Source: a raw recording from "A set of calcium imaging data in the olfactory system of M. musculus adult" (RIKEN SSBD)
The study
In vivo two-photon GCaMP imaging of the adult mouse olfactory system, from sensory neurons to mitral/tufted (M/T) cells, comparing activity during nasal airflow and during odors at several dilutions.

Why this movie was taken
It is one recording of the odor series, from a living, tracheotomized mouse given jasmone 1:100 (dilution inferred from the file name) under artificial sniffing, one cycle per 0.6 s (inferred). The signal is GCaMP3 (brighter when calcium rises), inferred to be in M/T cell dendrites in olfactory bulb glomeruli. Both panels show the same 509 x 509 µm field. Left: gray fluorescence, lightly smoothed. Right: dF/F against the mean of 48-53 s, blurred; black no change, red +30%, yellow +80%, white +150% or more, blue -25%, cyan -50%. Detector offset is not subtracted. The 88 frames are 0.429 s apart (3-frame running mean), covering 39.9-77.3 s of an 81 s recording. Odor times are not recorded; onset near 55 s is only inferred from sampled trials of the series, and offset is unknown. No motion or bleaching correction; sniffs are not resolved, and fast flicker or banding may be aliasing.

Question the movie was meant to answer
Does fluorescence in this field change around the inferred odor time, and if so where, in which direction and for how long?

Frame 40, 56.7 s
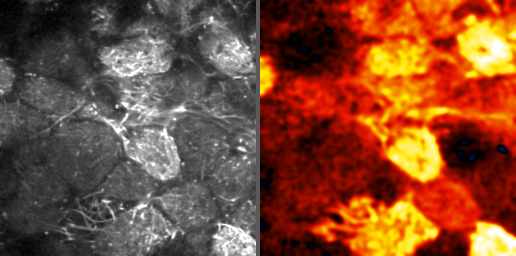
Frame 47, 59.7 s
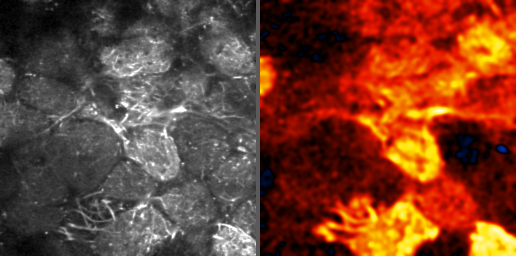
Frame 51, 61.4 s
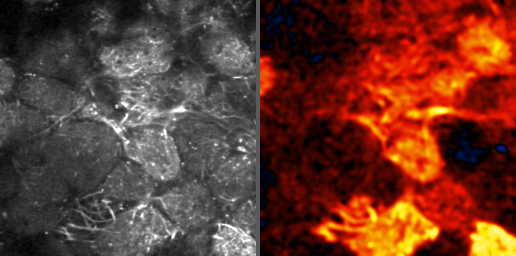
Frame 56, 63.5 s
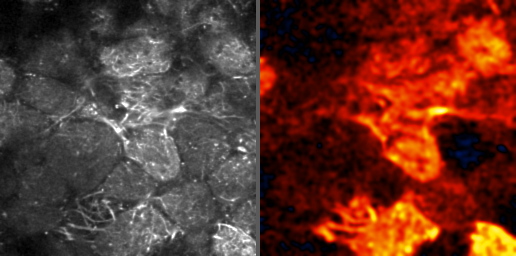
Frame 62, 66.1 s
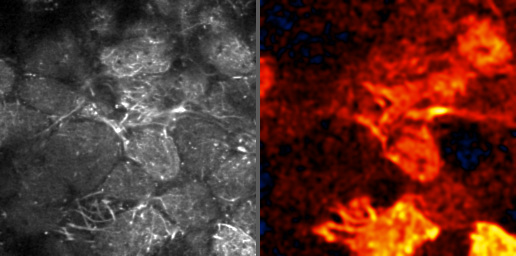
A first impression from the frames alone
One small territory is slow both to respond and to let go. Frames: it is unremarkable at 56.7 s, climbs while its neighbours fall, peaks near 60 s at about 60%, and stands alone as a compact patch at 68.3-69.6 s when the surrounding tufts are at or below reference. It remains about 10% up at 70.4 s and is gone near 73 s. Slow entry and slow exit in the same place suggest low-pass input or slow intrinsic calcium handling. A delay of odor arrival would not explain the slow exit unless odor also cleared late for its receptor. Inference: candidates are a receptor with high affinity, recurrent excitation, early inhibition that relaxes, or a cell type with slow calcium clearance. The surround's fall also improves its contrast, but its own trace rises in the notes.

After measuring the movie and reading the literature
One small glomerulus rises and falls slowly
In three of three repeats of the same smell in one mouse, one patch of output-neuron dendrites about 55 micrometres wide in the olfactory bulb built up its response more slowly than its neighbours and kept it about a second longer, for a reason these movies cannot settle.

What could not be tested comes first. There is no receptor-axon signal, other odor, other dilution or short pulse, so the cause of the slowness is open. A test meant to exclude slow calcium did not do so.

The observation holds in 3 of 3 trials from one field. Most jasmone-responsive glomeruli peak within about a second or two. One patch about 55 um wide, between the upper-central and upper-right glomeruli, has a sharp edge and tuft-like texture and is probably one small glomerulus. In the main movie it is at +41% at 56.7 s, peaks at +87% at 60.1 s, and is still +34% at 69.1 s when the ring around it is at +2%. Half-rise trails distant responding tissue by 0.48-0.64 s and half-fall by 0.97-1.42 s; 0 of 436 overlapping distant discs rise as late. Removing neuropil lengthens the lag; movement is at most a quarter of a pixel.

Two corrections narrow the reader's wording. The patch does not clearly start late: at 20% of peak it trails the ring by 0.28-0.35 s, under one frame, and at 80% by 0.92-1.37 s. It climbs slowly. And slow exit is not special: the bottom-left glomerulus leaves as late, though it enters on time.

A low-pass filter of 1.1-1.4 s fits better than a pure delay in 3 of 3 trials (R2 0.98-0.99 against 0.91-0.94). Where is the filter? The patch carries a 0.667 Hz rhythm, expected if 0.6 s sniffs are aliased. Its phase is 117-147 degrees from the surrounding ring, which none of 296 distant discs matches, so it is not simply leaked ring light. Its amplitude, 2.0-2.7% of plateau, is above the 1.3% that simulation leaves of a fully modulated source after a 1.4 s filter. But brief bursts could close that gap, such a filter would itself shift the phase, and slower fluctuations exceed the rhythm in the main movie. I therefore favour a cause upstream of calcium at about 65%: slow odor build-up and clearance, receptor kinetics, or circuit recruitment and relief of inhibition. Slow calcium stays at about 20%. A rise at offset hints at inhibition but is only 0.02-0.04 in raw traces.

The source paper could not be read. The nearest opened work shows slow facilitating and slowly returning glutamate drive onto M/T dendrites, followed by their calcium; another describes slow-rising and persistent glomeruli. What is left is both features in one territory, with an apparent sniff phase of its own: real and repeatable, but a new case of a known kind.

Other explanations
1. Slow calcium clearance or buffering in these dendrites: about 20%. For: symmetric low-pass fit in 3/3; attenuated, phase-shifted sniff signal is roughly what it predicts for strongly modulated input. Against: observed amplitude exceeds the simulated fully modulated case, most clearly after subtraction.
2. Odor sorption with slow arrival and clearance (inside the favoured class, about 25%). For: would slow both edges; jasmone is of low volatility (general knowledge). Against: a pure delay fits worse than a low-pass in 3/3; a spread-out arrival is still allowed. Untested.
3. Early inhibition that relaxes, or recruitment over sniffs (inside the class, about 25%). For: small rise at offset in 3/3 trials after subtraction. Against: in raw traces it is only 0.02-0.04, and subtraction of a falling surround can make it. Slow exit needs an added reason. Untested.
4. Slow receptor kinetics (inside the class, about 15%). Untested. High affinity alone predicts late exit but early entry (inference).
5. Motion, focus, neuropil contrast, processing: under 5%. In-plane shift at most 0.25 px; neuropil subtraction lengthens the lag. A focus change confined to one patch and repeated in 3/3 is unlikely but not measured.
6. One juxtaglomerular soma: under 5%, too large (inference).

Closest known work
Nearest: PMC8059884 (opened, passages). Glutamate onto M/T dendrites shows slow 'facilitating' rises, and prolonged increases that return slowly after odor offset; high concentration recruits slow rises in weakly responding glomeruli; paired M/T calcium follows glutamate (r 0.87, anesthetized). Same: both slow features, upstream of M/T calcium. Differs: other odors, indicator and durations; the features are listed as separate patterns. Left as new: both in one small M/T territory in 3 of 3 jasmone trials, and its distinct apparent sniff phase.
PMC6397951 (opened, passages): some glomeruli stay active after the odor and others rise slowly, by glomerulus-odor pair. Differs: mixed/juxtaglomerular cells, short odor.
PMC6768483 (opened, passages): receptor-input rise time varies with region and odor; sorption discussed. Differs: regional gradient.
PMC8127944 (opened, passages): no matching case in passages read.
PMC6826284 (not opened; abstract): questions nasal chromatography.
PMC6674558 (attempted, not available).

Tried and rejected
Claim that sniff modulation rules out slow calcium: withdrawn to 'disfavours' after simulation. 'Late start': withdrawn, the 20% lag is under one frame. Neuropil contrast as cause: rejected. Motion: at most 0.25 px. Baseline autocorrelation as a test of clearance: uninformative. Phase comparison with glomeruli at other heights: not used, rows are scanned at different times. Offset bump as release from inhibition: only a hint. The process below the patch as its dendrite: not established; its half-rise is on time.
Processing: the 3-frame running mean spreads edges by about one frame everywhere, so it cannot create a patch-specific lag of 0.5-1.4 s, but makes the 20% lag uncertain and strongly attenuates sniff-rate signals. Aliasing could disguise another fast rhythm as sniffing. Blur and missing offset subtraction change amplitudes more than timing. The excerpt (39.9-77.3 s) contains both edges. Raw data were not available.

